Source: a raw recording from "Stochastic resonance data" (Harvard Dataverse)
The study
The authors hold isolated rabbit sinoatrial node (heart pacemaker) cells under perforated-patch current clamp, inject sine-wave or noise currents of different amplitudes, and image calcium, to examine the role of stochastic resonance (noise helping a system respond to weak signals).

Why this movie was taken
It is one of forty calcium recordings, each with its own 10 s baseline before noise; some may be repeat trials on one cell. Here 25 pA white-noise current is injected through the pipette from 10 to 20 s (frames 201-400), with none at 0-10 s or 20-30 s. No drug is listed. Left: calcium indicator fluorescence (dye not recorded), grey. Right: same field as smoothed dF/F, black 0 to white 0.31, relative values only; movement or focus shifts also show. There are 600 frames, 50 ms each, each averaging 5 camera frames, binned 3x3. Timing follows the protocol and is consistent with a voltage trace not shown. Pixel size is unknown. Other cells or debris may be in view, and no label marks the patched cell. A straight horizontal step or fine grid is probably a camera artefact.

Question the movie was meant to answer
Does calcium activity in the cell differ before, during and after the noise current, and if so where and when?

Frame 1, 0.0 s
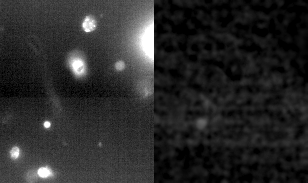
A sinoatrial node cell, the heart's pacemaker, fires without outside instruction by coupling two oscillators. At the surface membrane, HCN and calcium channels drive the slow diastolic depolarisation. Inside, the sarcoplasmic reticulum leaks calcium through ryanodine receptors as small local releases, and the Na/Ca exchanger turns these into inward current that helps bring the membrane to threshold. Each action potential then opens L-type channels and triggers a cell-wide calcium transient, which SERCA and the exchanger clear. Some isolated cells do not fire and show only weak local releases. The experiment asks whether noise current, due at 10 s, can lift such subthreshold activity into firing, or change a rhythm already present.

The best candidate for the pacemaker cell is the faint, long, slender body left of centre, whose dim indicator signal fits low resting calcium, although weak dye loading or poor focus could look the same. The compact, bright, granular bodies are probably rounded, calcium-overloaded or dying cells, or debris. At this baseline moment the slender cell shows no cell-wide transient: dF/F is near background, with only a faint rise toward its lower end. The small round body beside it is slightly raised too, perhaps through movement. One frame cannot separate a quiescent cell from one between beats.

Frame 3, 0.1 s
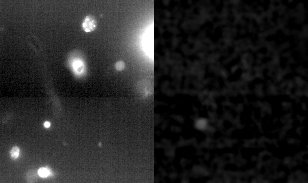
The slender cell stays without a cell-wide transient over this tenth of a second. The faint rise I noted toward its lower end has sunk back as dF/F fell across the whole field, cell-free areas included, so it is better treated as background flicker than as local calcium release. An action-potential transient would probably have lit the whole cell and still been decaying now, because SERCA and the Na/Ca exchanger usually need a few hundred milliseconds to clear it. The interval is still too short to tell a silent cell from one in diastole, and local releases this weak could be lost in the noise.

The small round body beside it keeps its raised signal while its surroundings dim. That steadiness suggests a slow offset from its reference level, perhaps bleaching, focus drift or slight movement, although sustained high calcium in a damaged cell is possible. It shows no beat.

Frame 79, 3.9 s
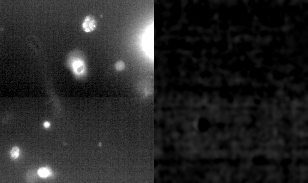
The slender cell is quiescent through this early baseline, since no cell-wide transient appears along its body at any moment in nearly four seconds. Rabbit pacemaker cells that fire spontaneously usually beat more than once per second near body temperature, so silence is now far more likely than one long diastole. Its lower end is faintly raised again near 0.6 to 0.8 s, but barely above the flicker in cell-free areas, so weak local sarcoplasmic reticulum release is neither shown nor excluded. Its membrane and calcium oscillators may be too weakly coupled to reach threshold, though dim loading would also hide small signals.

The small round body's raised signal fades over about two to three seconds, then becomes a sharp dip with a thin raised rim on one side as the body shifts slightly that way. That pairing indicates displacement, not calcium falling, and makes my earlier suggestion of sustained high calcium less likely.

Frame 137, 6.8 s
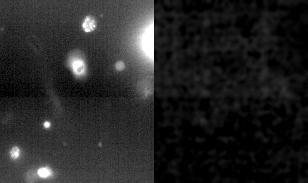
The slender cell stays quiescent, with no cell-wide transient at any moment through 6.8 s. Faint patches near its lower half around 5.4 and 5.9 s neither persist nor spread along the cell, and are no stronger than the flicker in cell-free areas, so they cannot be counted as ryanodine-receptor releases. The cell's signal varies little more than the empty field beside it, so even a slow or irregular rhythm is absent here, unless dye loading is too weak to show one. A resting potential that settles below threshold, with too little inward current from the exchanger and membrane channels, would explain this silence, but calcium imaging alone cannot show it.

The small round body's sharp dip is gone by 4.4 s, which supports brief displacement rather than a change in calcium. The broad dF/F bands cross cells and empty areas alike, so they are not cellular signals.

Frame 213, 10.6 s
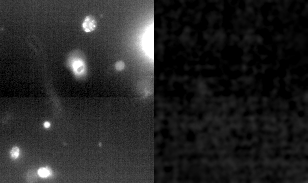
The slender cell stays silent to the end of baseline, then gives its first cell-shaped calcium rise about 0.3 s after the noise was due to begin. At 10.3 to 10.35 s a faint streak follows the axis from the shaft through mid-cell into the lower body for about a tenth of a second, while empty field beside it stays flat. It reaches only about 5% of what a later full transient would need to be conspicuous in this dim cell, so it is no action-potential transient. Its spread along much of the cell suggests that a brief depolarisation opened some L-type channels along the membrane without reaching threshold, although one weak event could still be a small release from the sarcoplasmic reticulum. In other work, non-firing pacemaker cells are alive and generate subthreshold signals (PMC9780451). The faint streak at 7.5 s and the patch at 10.6 s stay within the flicker seen throughout baseline, so neither counts as release.

The small round body brightens by 7.5 s and fades over about two seconds, this time without a clear paired dip. Focus drift is likely, though a slow calcium rise in a damaged cell becomes possible again. Its onset precedes the noise.

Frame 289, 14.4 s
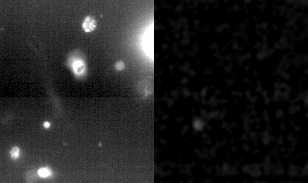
The slender cell still fires no cell-wide transient of any size that would mark an action potential through 14.4 s, but it is no longer silent. A short mid-cell rise appears at 11.2 s, and at 12.3 to 12.35 s a weak signal lights the lower body, mid-cell, shaft and, a frame step later, the looped upper end, then vanishes within about 0.1 s. Such brief rises over most of the cell do not occur in the ten seconds of baseline, so the cell's calcium activity has changed with the noise. The near-simultaneous appearance fits small depolarisations that open some L-type channels and recruit little sarcoplasmic reticulum release. A spreading local release cannot be excluded for events this faint. If this is the patched cell, 25 pA noise is moving its membrane close to threshold without crossing it. At 13.2 s nothing on the cell exceeds the flicker.

The small round body's signal appears at the body's upper edge, then one side, then the other, before filling the body by 13.8 s and lying slightly off-centre at 14.4 s. Jostling with focus drift explains this better than calcium release, although a slow calcium rise in a damaged cell could contribute.

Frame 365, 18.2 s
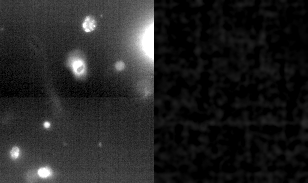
The slender cell gives its strongest weak rise so far at 15.55 to 15.6 s. The signal appears within one frame step along the lower body, mid-cell, shaft and looped upper end, and is almost gone by 15.65 s, so it lasts only about 0.1 s. Because it rises from a quiet cell, it is not the tail of a missed beat. Its near-simultaneous spread fits a brief subthreshold depolarisation, with some L-type entry and little recruited release, better than a travelling wave. A patch confined to mid-cell and the lower body at 14.7 s, and a fainter streak along the shaft and mid-cell near 16.0 s, show the same activity at smaller scale. A separate round body also brightens, but slowly and for more than a second, so a focus or illumination shift does not explain the cell's brief signal. If this is the patched cell, the noise repeatedly nudges its membrane without yet carrying it to threshold. From about 16.6 to 18.2 s it is again close to background.

The small round body's signal fades by 15.1 s, shows only a one-sided rim around 15.6 s, then disappears, again favouring movement over calcium release.

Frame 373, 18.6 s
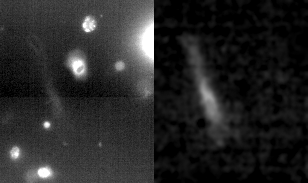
The slender cell now fires its first unmistakable cell-wide calcium transient, about 8.6 s into the scheduled noise. dF/F goes from background to a clear signal along nearly the full cell length in one 0.05 s frame step, while the other bodies show no matching rise, which argues against an illumination or focus shift. Such simultaneous onset fits an action potential opening L-type channels and triggering ryanodine receptors along the cell, because a calcium wave would be expected to reach the two ends at different times. The stronger signal in the middle and lower part may reflect thickness, focus or greater release. No build-up exceeds flicker beforehand, so a preceding local release is not shown.

The cell is therefore excitable and adequately loaded, so weak dye no longer readily explains the silence of the baseline. Noise probably carried a subthreshold membrane to threshold. A second recording in this dataset, under 12.5 pA noise, also fires at this moment of its noise period, and its weaker earlier rises coincide with several seen here. That suggests the same noise waveform was replayed and sets the timing in both, although voltage is not shown.

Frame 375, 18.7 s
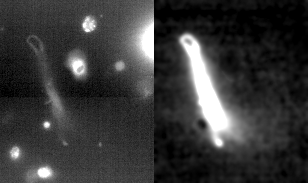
The slender cell completes the upstroke of a full action-potential-type calcium transient. The 18.6 s signal was only its foot: dF/F now exceeds the display limit from the looped upper end almost to the lower tip, with most of the jump coming in one frame step. The raw indicator signal reaches its peak here, about 0.1 s after onset, so calcium supply through L-type channels and ryanodine receptors is now just matched by removal through SERCA and the Na/Ca exchanger. Every part of the cell reaches half its peak within about 0.02 s of the others. This supports membrane excitation triggering ryanodine receptors throughout the cell, rather than a wave passing along it. Saturation of dF/F hides its true peak, but the raw rise is largest in mid-cell.

The cell does not visibly shorten, which would fit the sparse myofilaments known in pacemaker cells. The haze around its lower end is probably out-of-focus cell light.

The brief rise at 15.6 s reached only about 7% of this one and also appeared along much of the cell, which fits a depolarisation that fell short of threshold.

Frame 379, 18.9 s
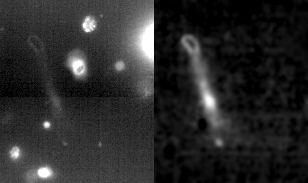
The slender cell is now clearing its calcium transient: removal by SERCA and the Na/Ca exchanger outpaces release as ryanodine receptors close and the membrane presumably repolarises. The raw indicator signal has been falling since its peak at 18.7 s and is down to about a fifth by 18.9 s. It stays above half its peak for only about 0.22 s. In dF/F the two ends fall below the display limit first and a mid-cell stretch last, but this ordering comes from how high each part rose. Measured against its own peak, the middle falls at least as early as the ends, which hold their raised calcium slightly longer. No travelling front appears, so the whole cell recovers together, as expected after a single membrane event.

Such fast clearance fits a brief action potential followed by strong reuptake. The earlier quiet stretches contain no comparable transient at any moment, so this cell was truly not firing before now. The neighbouring round body's dark dip persists without following this decay, so it is probably movement or focus.

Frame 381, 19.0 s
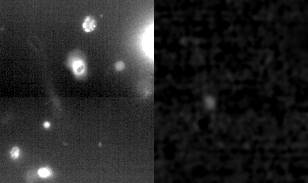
The slender cell has almost finished clearing its transient, with SERCA and the Na/Ca exchanger returning most of the cytosol to near resting calcium. The looped upper end, shaft and lower tip sink to background within about 0.1 s, while a compact oval patch in mid-cell fades in place and is the last signal left. From foot to near rest the transient takes about 0.4 s.

The patch neither spreads nor re-brightens, so it is the tail of the same transient, not a new ryanodine-receptor release. It lies where the raw signal had risen highest, and measured against its own peak it decays no more slowly than the rest of the cell. A thicker or better-focused region that rose higher therefore explains it. The nucleus is a weaker candidate: in rat ventricular cells nuclear calcium rises later and decays more slowly than cytosolic calcium (PMC6373492), but here the patch peaked with the cell's other parts or earlier. No nuclear marker decides this.

No second beat follows immediately, so full firing within the noise still rests on a single event.

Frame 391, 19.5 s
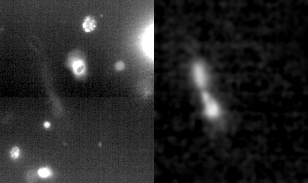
The slender cell releases calcium again over most of its length, starting about 0.75 s after its first transient began. Between them it sits at background from about 19.1 to 19.3 s, having restored near-resting calcium and probably recovered enough excitability to respond again.

This onset is uneven: a diffuse rise appears at or just beyond the lower body from 19.35 s, strengthens along the lower cell one frame step later, then lower body and shaft both light strongly by 19.5 s while the looped upper end stays faint. The lower body reaches half its peak at about 19.35 s, mid-cell and shaft at about 19.43 to 19.46 s. The first transient showed no such delay. That order suggests a ryanodine-receptor release near the lower end, whose exchanger current could have helped noise depolarise the membrane. A fast calcium wave without an action potential, or uneven early release, would also fit. Because the haze there rises first, it probably reports calcium in a defocused part of the cell, not only stray light as I suggested.

Two closely spaced events hint at a brief rhythm, but do not prove noise caused the second.

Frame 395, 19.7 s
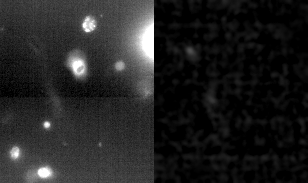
The slender cell completes a smaller, less synchronous second calcium release, then clears it to near rest within about 0.2 s. Its raw signal peaks at roughly a fifth of the first transient. dF/F stays below the display limit, and the signal reaches the looped upper end and lower tip at 19.55 to 19.65 s, only as the lower body and shaft are already dimming. A compact spot then strengthens at the upper end and outlasts the rest at 19.7 s, so the activity shifts from the lower body toward the upper end in about 0.2 s, with the lower tip also joining late. This favours ryanodine-receptor release recruited region by region, perhaps as a fast wave, over one synchronous action potential. Incomplete sarcoplasmic reticulum refilling or receptor recovery after the first transient probably limited it, though a weak action potential remains possible.

The mid-cell patch lingers again but brightens briefly, on the camera step line, and is not last this time, which further weakens the nuclear explanation.

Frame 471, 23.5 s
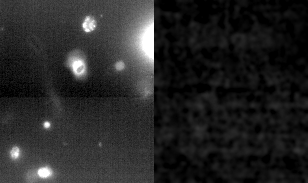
The slender cell switches to confined calcium releases just after the noise was due to stop. It is at background from 19.75 to 20.2 s, so no third cell-wide transient occurs. At 20.3 s a strong mid-cell patch appears from rest within a frame step or two, trails slightly into the shaft and is gone by 20.45 s, while both ends stay quiet. Weaker patches follow in mid-cell and the lower body from 20.6 to 21.8 s. At 21.9 to 22.1 s the strongest one starts on the lower side of mid-cell, covers about a quarter of the cell length and fades within about 0.25 s. A faint spot at 22.85 s is the last in this stretch.

These look like spontaneous ryanodine-receptor releases. The earlier weak rises during noise appeared along much of the cell at once, as a membrane signal would, whereas these stay local. L-type entry during the recent firing may have raised the sarcoplasmic reticulum load, though this is not measured. Their exchanger current evidently did not bring the cell back to firing, since no full transient appears through 23.5 s.

The small round body's rise fades over about two to three seconds, as it did in baseline.

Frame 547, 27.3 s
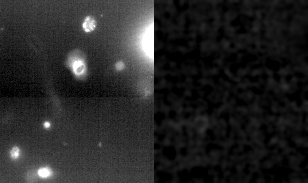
The slender cell stays near resting calcium from 23.5 to 27.3 s, with no cell-wide transient at any moment, now more than seven seconds after the noise was due to stop. Its local releases die down: only faint mid-cell or lower-body patches remain, near 24.5 to 24.8 s, at 25.2 s and at 26.5 s. Each only slightly exceeds the largest flicker seen in baseline, and the 24.8 s pair coincides with a camera-wide brightening, so they are probable at best as weak ryanodine-receptor releases.

This silence fits a membrane resting below threshold again once the injected fluctuations end. The waning patches would fit a sarcoplasmic reticulum load returning to its quiet level without further action potentials, though load is not measured.

The small round body shows a one-sided rise at 24.2 s and a faint ring at 27.3 s, shapes that again favour movement or focus drift over calcium release.

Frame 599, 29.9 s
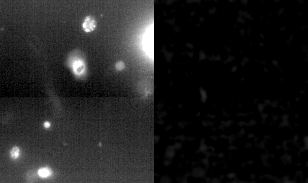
The slender cell ends the recording at rest, with no cell-wide transient and no local release above baseline flicker from 27.3 to 29.95 s. The small elongated mark in mid-cell at 29.9 s stands out only because the background there has gone unusually dark. It is no stronger than ordinary baseline flicker, and no transient precedes it, so it does not show activity without noise. The cell is as quiet now as before the current, almost ten seconds after the noise was due to end.

Over the whole recording, calcium activity follows a sequence: silence in baseline, brief weak rises soon after the noise begins, one synchronous transient and one smaller, uneven release late in the noise, then confined mid-cell releases that fade over the following seconds. That fits noise moving a quiescent cell's membrane near threshold and occasionally across it, with a short aftermath of local sarcoplasmic reticulum release. One trial without voltage or a no-noise run of the same cell cannot establish the cause.

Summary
A sinoatrial node cell paces the heart by coupling membrane currents to calcium release from the sarcoplasmic reticulum. Local releases drive inward Na/Ca exchange current, and action potentials open L-type channels that trigger release throughout the cell. The slender cell, presumed to be the patched one, was silent through the whole baseline. From 0.3 s after noise onset it gave brief weak rises, the clearest at 10.3, 12.3 and 15.6 s, each lasting about 0.1 s and spread over much of the cell. They reached about 4 to 7% of a full transient, as subthreshold depolarisations might. At 18.6 s calcium rose simultaneously along the cell, peaked at 18.7 s and cleared in about 0.4 s, which fits an action potential, although voltage is not shown. A second release, about a fifth as large, began at 19.35 s in the lower body, reached the upper end about 0.2 s later and cleared by about 19.7 s. After the noise the cell made confined mid-cell releases, the strongest at 20.3 and 21.95 s. These faded over the next seconds, and the last three seconds were as quiet as baseline.

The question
Yes, calcium activity differs between the three periods. Before noise (0 to 10 s) nothing exceeds flicker. During noise there are weak rises over much of the cell, then one whole-cell transient (18.6 to 19.0 s) and one uneven release moving from the lower body toward the upper end (19.35 to 19.7 s). After noise there are only local releases in mid-cell and the lower body, mainly from 20.3 to 22.1 s. The 15.6, 18.7, 19.5 and 21.95 s frames show the activity best; 5 and 29 s show the contrast. The timing supports noise as the driver, but one trial without voltage or a no-noise run of the same cell cannot prove it.

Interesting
1. The weak rises and the firing seem locked to the noise waveform. Another recording of this dataset, under 12.5 pA noise, has rises at many of the same moments (near 12.3, 14.7, 15.6 and 16.0 s) and also fires at about 18.6 s. The match is best with no time shift and is absent in baseline, which suggests the same waveform was replayed. It kept firing for about seven seconds after its noise, so the aftermath differs between recordings. The injected current trace, or repeats with a different waveform, would test this.

2. The second release is smaller and less synchronous than the first, less than a second earlier. Incomplete sarcoplasmic reticulum refilling or ryanodine-receptor recovery could explain this, as could a wave without an action potential. The difference is clear, its cause uncertain. Line-scan imaging with voltage, paired stimuli at varied intervals and caffeine tests of store load could separate these.

3. Calcium events during noise appear along much of the cell together, whereas those after it stay local. The first pattern suggests membrane depolarisation, the second spontaneous ryanodine-receptor release, perhaps from stores loaded by the recent firing. Confidence is moderate, because the early events are faint. Blocking L-type channels or ryanodine receptors would test it. The mid-cell patch left after the first transient is not a separate slow compartment: relative to its own peak it clears about as fast as the rest.

4. The upper end lights as a ring around a dark centre at 18.7 s. It could enclose a dye-free vacuole, or be a folded cell process with a gap. The shape is clear, its identity unknown. Membrane dye with a confocal z-stack would decide.

